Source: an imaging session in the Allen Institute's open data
# Interneurons that quieten for strong gratings, and can beat at 4 Hz when the mouse stops

Strong visual input is expected to recruit inhibition. In this patch of mouse primary visual cortex it mostly did the reverse. Three quarters of the inhibitory neurons were more active in front of an empty grey screen than after a second of high-contrast moving stripes. Only about one in eleven was lastingly driven by those stripes.

The same cells had a second mode. When the mouse stopped running, a grating of moderate contrast could throw both groups into a shared rhythm of about four beats per second. The imaging was fast enough to show the single beats, and the average order of the cells within them.

## The circuit and the experiment

Cortical inhibition comes from several families of cells. Parvalbumin (PV) cells inhibit the cell bodies of excitatory neurons and tend to follow local activity. Somatostatin (SST) cells inhibit dendrites and other interneurons, and respond well to large, strong stimuli. VIP cells inhibit SST cells and are active during running. LAMP5 and SNCG cells make up most of the rest. Here the calcium indicator jGCaMP8s was targeted to all inhibitory families, so any family name given to a recorded cell is a guess.

Two planes were imaged 43 times per second in a seven-month-old female. They yielded 132 usable cell bodies: 60 at a depth of 164 µm, in layer 2/3, and 72 at 306 µm, probably near the border with layer 4. No cell appeared to be counted in both planes. Activity is given as ΔF/F, the percentage by which fluorescence exceeds a cell's baseline. Zero does not necessarily mean silence.

The mouse belonged to a learning study, but on this day it only watched. It saw 1,092 drifting gratings in eight directions, each lasting two seconds and followed by one second of grey, interleaved with 28 blank trials. Two blocks varied contrast from 5 to 80% at a drift rate of 1 Hz. Two varied drift rate from 1 to 15 Hz at 80% contrast. Six minutes of grey divided the hour. The mouse ran for 80% of the time and stood still for 13%.

The logged grating times were 20 seconds early in all four blocks and have been shifted accordingly. Grating identities were inferred from numbered conditions and, where possible, checked against the responses. Unless stated otherwise, response sizes refer to the last second of a grating.

## Strong gratings turn most interneurons down

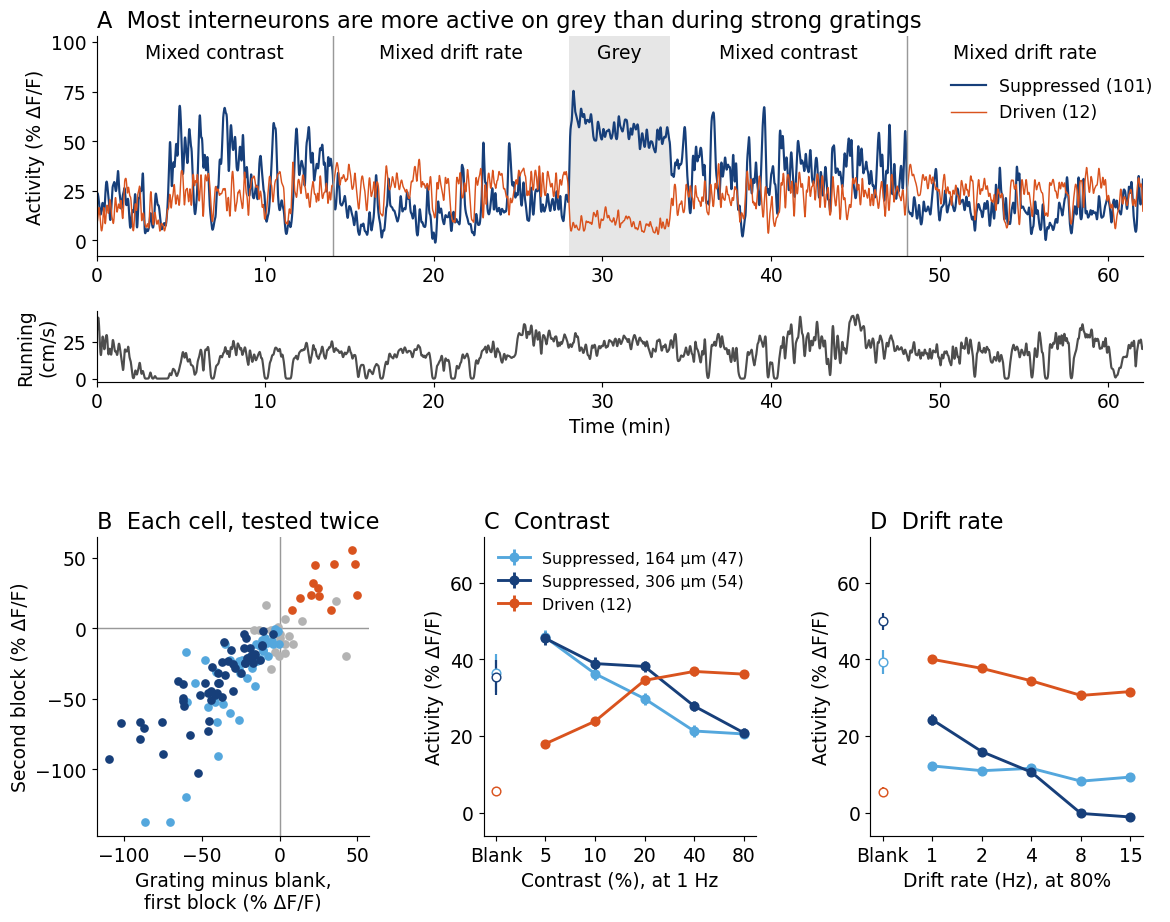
In the blocks where every grating had 80% contrast, 101 of the 132 cells (77%) were significantly less active than on blank trials. Twelve (9%) were more active. I call these the suppressed and the driven cells. Mean activity over all cells was 38% on blanks and 14% during gratings. Of 110 cells that fell below their blank level in the first such block, 108 did so again in the second. Context mattered: the same strong 1 Hz grating suppressed 90 cells in these blocks but 63 in the mixed-contrast blocks.

Running mattered a great deal: over the grating blocks, activity averaged 27% during running and 11% at rest. But running does not explain the suppression. At matched speeds, activity was 48% during the long grey period and 20–21% across the high-contrast blocks on either side. In the still mouse, strong gratings still took the suppressed cells from 14% to zero. Nor is it just light from the surrounding mesh of inhibitory fibres, the neuropil, which also dimmed. With that signal subtracted in full, 83 cells remained suppressed.

Faint gratings worked the other way. At 5% contrast, 45 cells rose above their blank level and none fell significantly below it. The suppressed cells averaged 46% at that contrast, 36% on blanks and 21% at the highest contrast. Their rise during faint gratings appeared only when the mouse ran.

Other work has shown this pattern in VIP cells, which respond to faint gratings and are suppressed by strong ones (Millman et al., 2020, eLife). The surprise is how many cells share it here. In a survey using half-second gratings up to 60° wide, SNCG cells and some VIP and LAMP5 cells were suppressed, but responsive PV and SST cells were almost always excited (Bugeon et al., 2022, Nature). Duration may explain part of the difference. Here too, the first half second of a strong 1 Hz grating excited 57 cells and suppressed only 13.

My guess is that these gratings, presumably filling the screen, went on to lower the activity of the whole local network, and that many PV cells followed it down. Compared with small stimuli, large ones are known to reduce both the excitation and the inhibition that cortical neurons receive (Ozeki et al., 2009; Adesnik, 2017). Excitatory cells were not recorded, so this remains untested.

## Drift rate separates the two depths

The deep suppressed cells cared greatly how fast the stripes moved. From 50% on blank trials, their activity fell to 24% at 1 Hz, 16% at 2 Hz, 11% at 4 Hz and about zero at 8 and 15 Hz. Activity declined significantly with drift rate in 59 of all 72 deep cells, and rose in seven.

The upper suppressed cells were already near their minimum at 1 Hz. From 39% on blanks, they dropped to between 8 and 12% at every rate. Only 30 of the 60 upper cells declined with drift rate, and 14 did the opposite. One climbed from 41% at 1 Hz to 118% at 15 Hz.

A likely reading is that deep cells receive two opposing influences. One is excitation that follows slow stripes, perhaps from the thalamus or layer 4. The other is a suppression that persists at high speed. Fast gratings would remove the first and expose the second. In keeping with this, deep cells followed the individual stripes at 2 and 4 Hz more closely than upper cells, while neither population clearly followed them at 8 or 15 Hz. With one field at each depth, the difference could reflect the mix of cell types as much as the layer.

## A driven minority that is sometimes too late to be the cause

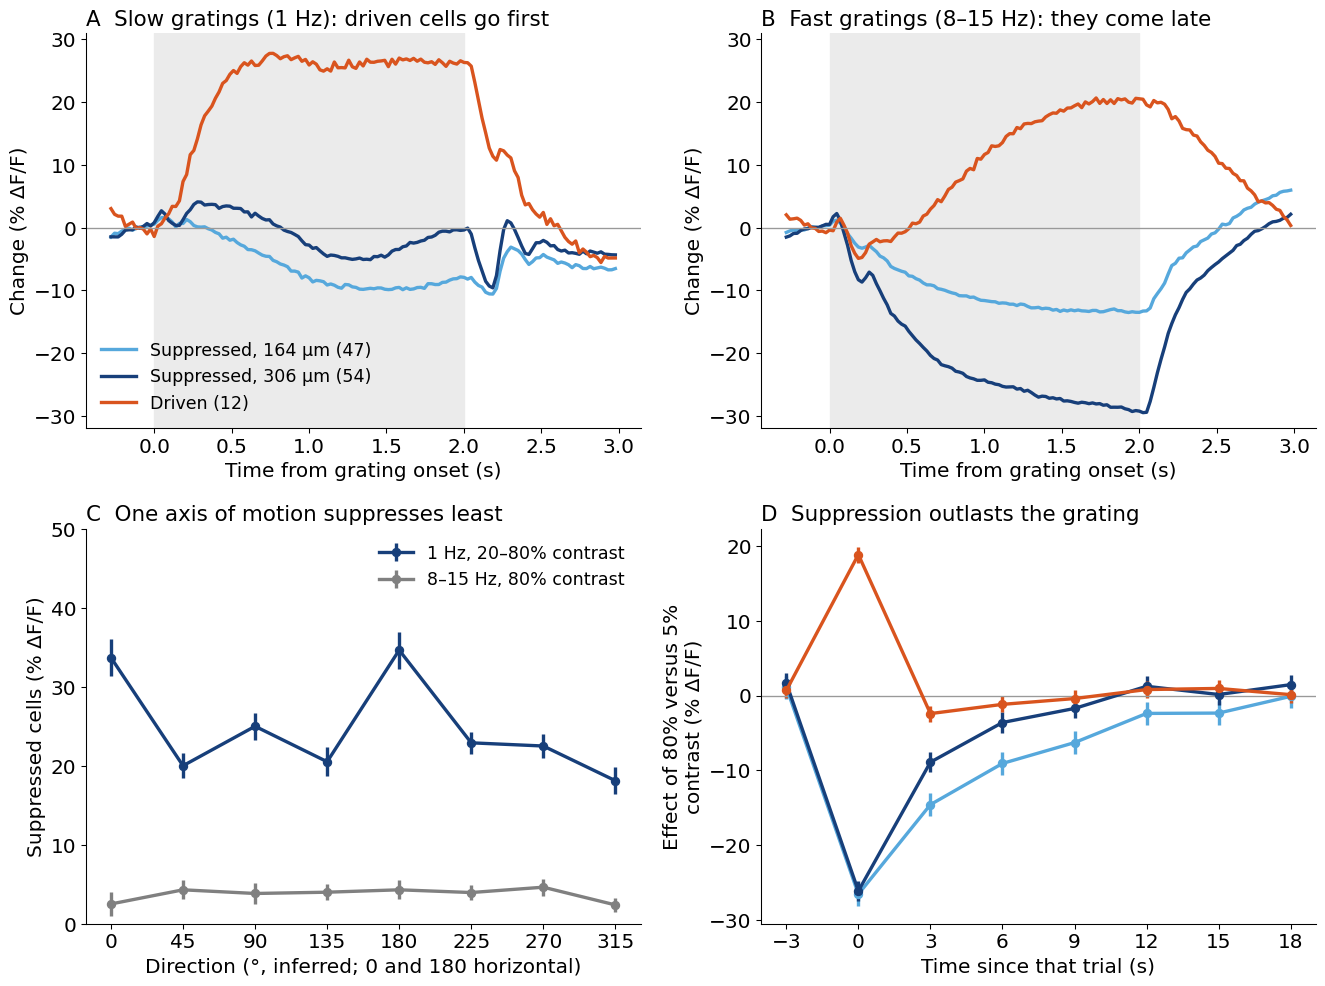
Eleven of the twelve driven cells lay in the deep plane. Because the neuropil dims around them, only three stand out unless its light is subtracted. The group stayed near baseline on the long grey screen, at 9%. It reached 18% at the faintest contrast and levelled off near 35% from 20% contrast upward. Low activity on grey and a liking for strong, large gratings suggest SST cells. Because SST cells inhibit other interneurons, they are the obvious suspects for the suppression.

With slow gratings the timing fits (panel A). The driven cells reached half their rise 0.28 seconds after onset. The suppressed cells first rose slightly, and reached half their fall only at 0.9 seconds.

With fast gratings the order reversed (panel B). Deep suppressed cells were falling within about 0.15 seconds, and the suppressed group was halfway down by 0.44 seconds. The driven cells took 0.95 seconds to get halfway up, although three or four of them did respond early.

Trial-to-trial fluctuations do not settle the matter. With stimulus and running accounted for, the mean correlation was 0.36 among suppressed cells and −0.01 between cells of the two groups. During fast gratings the two group averages did move in opposition (−0.27), as inhibition would predict, but the sign depends on how much neuropil is subtracted.

On timing alone, the driven cells may contribute to the slow suppression, but as a group they are unlikely to start the fast one. That could begin with a loss of excitation, with the few early cells, or with inhibitory cells outside these planes.

## One axis of motion partly escapes

The suppressed cells shared a direction bias (panel C). With slow gratings of 20–80% contrast, their activity was 34% for one pair of opposite directions, 24% for the perpendicular pair and 20% for the diagonals. By the inferred labels, the favoured pair is horizontal motion of vertical stripes. Its advantage over the diagonals was significant in 97 of the 101 cells and appeared in all four blocks.

The mouse ran a little faster for this axis, 21 versus 18 cm/s, but allowing for speed left the difference almost unchanged. The driven group showed no significant advantage for it. At 8–15 Hz the bias vanished.

A bias shared by nearly every cell points to a common input. Millman and colleagues found that VIP cells favour faint front-to-back motion, the kind that running produces. The bias here differs, since both directions along the axis did equally well and it held at high contrast. It could arise from uneven orientation preferences among the excitatory cells that these interneurons pool. Eye movements or the shape of the screen could also produce it.

## Suppression lingers for seconds but does not wear out

A strong, slow grating left a trace over the next three trials (panel D). Of its effect on the suppressed cells, 44% remained three seconds later, 23% after six seconds and 15% after nine. By twelve seconds none was detectable. The trace was stronger in upper cells, which kept 55% at three seconds, than in deep cells, which kept 34%. As a result, a faint grating brought the suppressed cells to 46% after another faint one, but to only 35% after a strong one.

Slow clearance of calcium may contribute, but it is unlikely to be the whole explanation. The cells recovered sooner from the deeper suppression. One second after a 15 Hz grating they were back at 30%, whereas after a 1 Hz grating they were at about 20%. The driven cells showed no lingering excitation that could hold them down. My guess is that slow gratings adapt the excitatory input, which then takes seconds to recover, while fast gratings mainly interrupt it.

Over the hour, little changed. The suppressed cells averaged 10% during gratings in both high-contrast blocks, which began 34 minutes apart. The driven cells slipped from 37% to 33%. The suppressed cells' high activity on grey was also durable, easing from 63% in the first minute to 52% in the sixth at nearly the same running speed.

## At rest, moderate gratings set off a 4 Hz rhythm

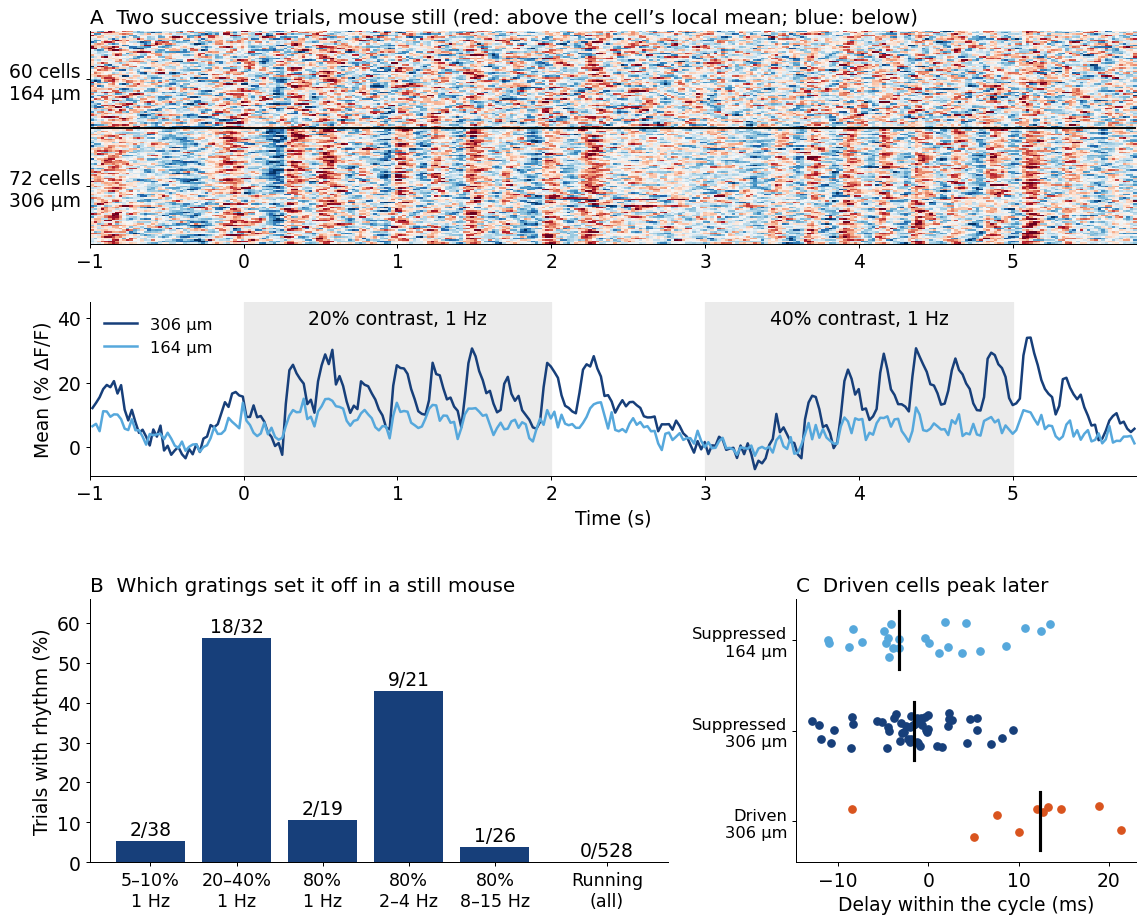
On 38 occasions the deep population broke into a regular oscillation lasting at least a second. The median bout lasted 2.1 seconds and had a frequency of 4.2 Hz, with most between 4.1 and 4.9 Hz. Panel A shows two strong examples. The stripes were passing once per second, so the brain was supplying this frequency itself.

The rhythm needed a still mouse. It filled 15% of the time at rest and appeared on none of 528 trials of continuous running. It grew more likely as rest went on, occupying 2% of the first second after a stop and 28% of the time beyond twelve seconds. Gratings were the usual trigger: 34 of the 38 bouts began within 0.4 seconds of a grating's onset. The mouse hardly stopped during the long grey period, so spontaneous bouts could not be assessed.

Unexpectedly, the strongest gratings were poor triggers (panel B). At 1 Hz drift, the rhythm appeared on 2 of 38 still trials at 5–10% contrast, on 18 of 32 at 20–40%, and on only 2 of 19 at 80%. At that highest contrast, drift of 2–4 Hz restored it, on 9 of 21 trials. It did not lock to those stripes but ran faster, at about 4.7 Hz with 2 Hz drift and 5.0 Hz with 4 Hz drift. Drift of 8–15 Hz seldom started it, on 1 of 26 trials. The samples are small, but the differences in incidence exceed chance (p < 0.001), and the peak at middle contrasts appeared in both contrast blocks.

Rhythms of 3–5 Hz are known from electrical recordings in mouse visual cortex. They reduce visual responses (Einstein et al., 2017) and have been tied to the loop between thalamus and cortex (Nestvogel and McCormick, 2022), though their origin is debated. Familiar stimuli promote a similar rhythm (Gao et al., 2021, Journal of Neuroscience). One session cannot show whether familiarity mattered here. The dependence on running was stricter than in the studies Gao and colleagues discuss, where the rhythm also occurred during movement.

My guess is that the resting circuit oscillates within a window of input strength. Faint gratings fail to start it, and strong, slow ones may drive the thalamus too steadily for it to continue.

## Within each beat, the driven cells come last

Cells that moved in opposite directions during gratings rose and fell together in the rhythm. In all, 125 of the 132 cells were locked to it, including all twelve driven cells. The neuropil oscillated nearly as strongly, and with its signal subtracted in full, 92 cells remained in step: 63 of 72 deep cells and 29 of 60 upper ones. The typical swing was 12% in deep cells and 3% in upper cells. Brain movement is an unlikely source, because the wheel was still, cell bodies and neuropil brightened together, and the rhythm depended on what was on the screen.

Suppressed cells at the two depths peaked within about 2 milliseconds of each other. The ten driven cells with a clear rhythm peaked about 14 milliseconds after their deep suppressed neighbours (panel C). The delay was 12 milliseconds in the first half of the session and 16 in the second. It is shorter than one imaging frame and is measurable only as an average over hundreds of beats. Its size ranged from 5 to 24 milliseconds depending on how much neuropil was subtracted, but its sign held.

The two groups were defined by their grating responses alone, so the delay is separate evidence that they are different kinds of cell. It fits known synaptic properties: excitatory synapses onto PV cells are strongest at the start of a burst, whereas those onto SST cells strengthen as it continues. Slower calcium handling in the driven cells could give the same result. The larger swing at depth would suit a rhythm that enters through layer 4.

## A possible echo of the rhythm during running

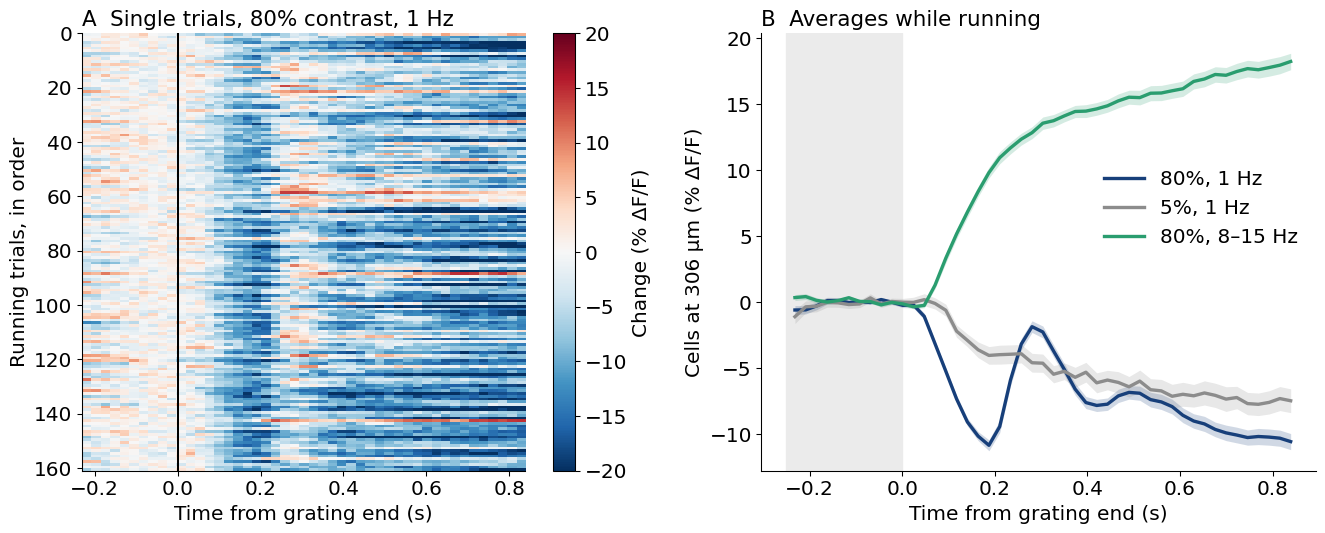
The running circuit did not sustain the oscillation, but it could still ring briefly. When a strong 1 Hz grating ended, deep activity dropped by 11 percentage points, reaching a trough at 0.19 seconds. It rebounded to a peak at 0.28 seconds and showed a much smaller crest near 0.5 seconds. That spacing, a little over 0.2 seconds, is close to the period of the resting rhythm.

The dip and rebound were reliable. On 93% of 161 running trials the notch was deeper than on nearly all blank trials. Pooling running and still trials, it was significant in 122 of the 132 cells. After gratings of 20–40% contrast, activity dropped almost as far, by 8 points, but barely rebounded. The notch was weaker after 2 Hz drift and absent after 4 Hz or faster. After the fastest gratings, activity simply climbed back.

This fits the idea that slow gratings excite the deep cells even while suppressing them overall. Removing fast gratings released the cells at once. Removing slow ones made activity fall further, as though a supporting input had been withdrawn, although a brief burst of inhibition could do the same. The rebound may come from the circuit that generates the resting rhythm, damped by running. The similar period is the main evidence for that link, and the gratings that best started the rhythm were not those that rang most.

## What this session adds

In this mouse, most interneurons kept up a high level of activity during running in front of a blank or nearly blank screen. Strong patterns lowered it for seconds and recruited a small, mostly deep group instead. At rest, moderate patterns could bind both groups into one rhythm.

These are calcium signals from one animal, and cells that are bright and active are the easiest to find, so the proportions may overstate the suppressed group. Pupil size was unavailable, leaving running as the only measure of arousal. The clearest prediction concerns identity: the twelve driven, late-peaking cells should be mostly SST cells, and the suppressed majority should include many PV cells as well as VIP cells.

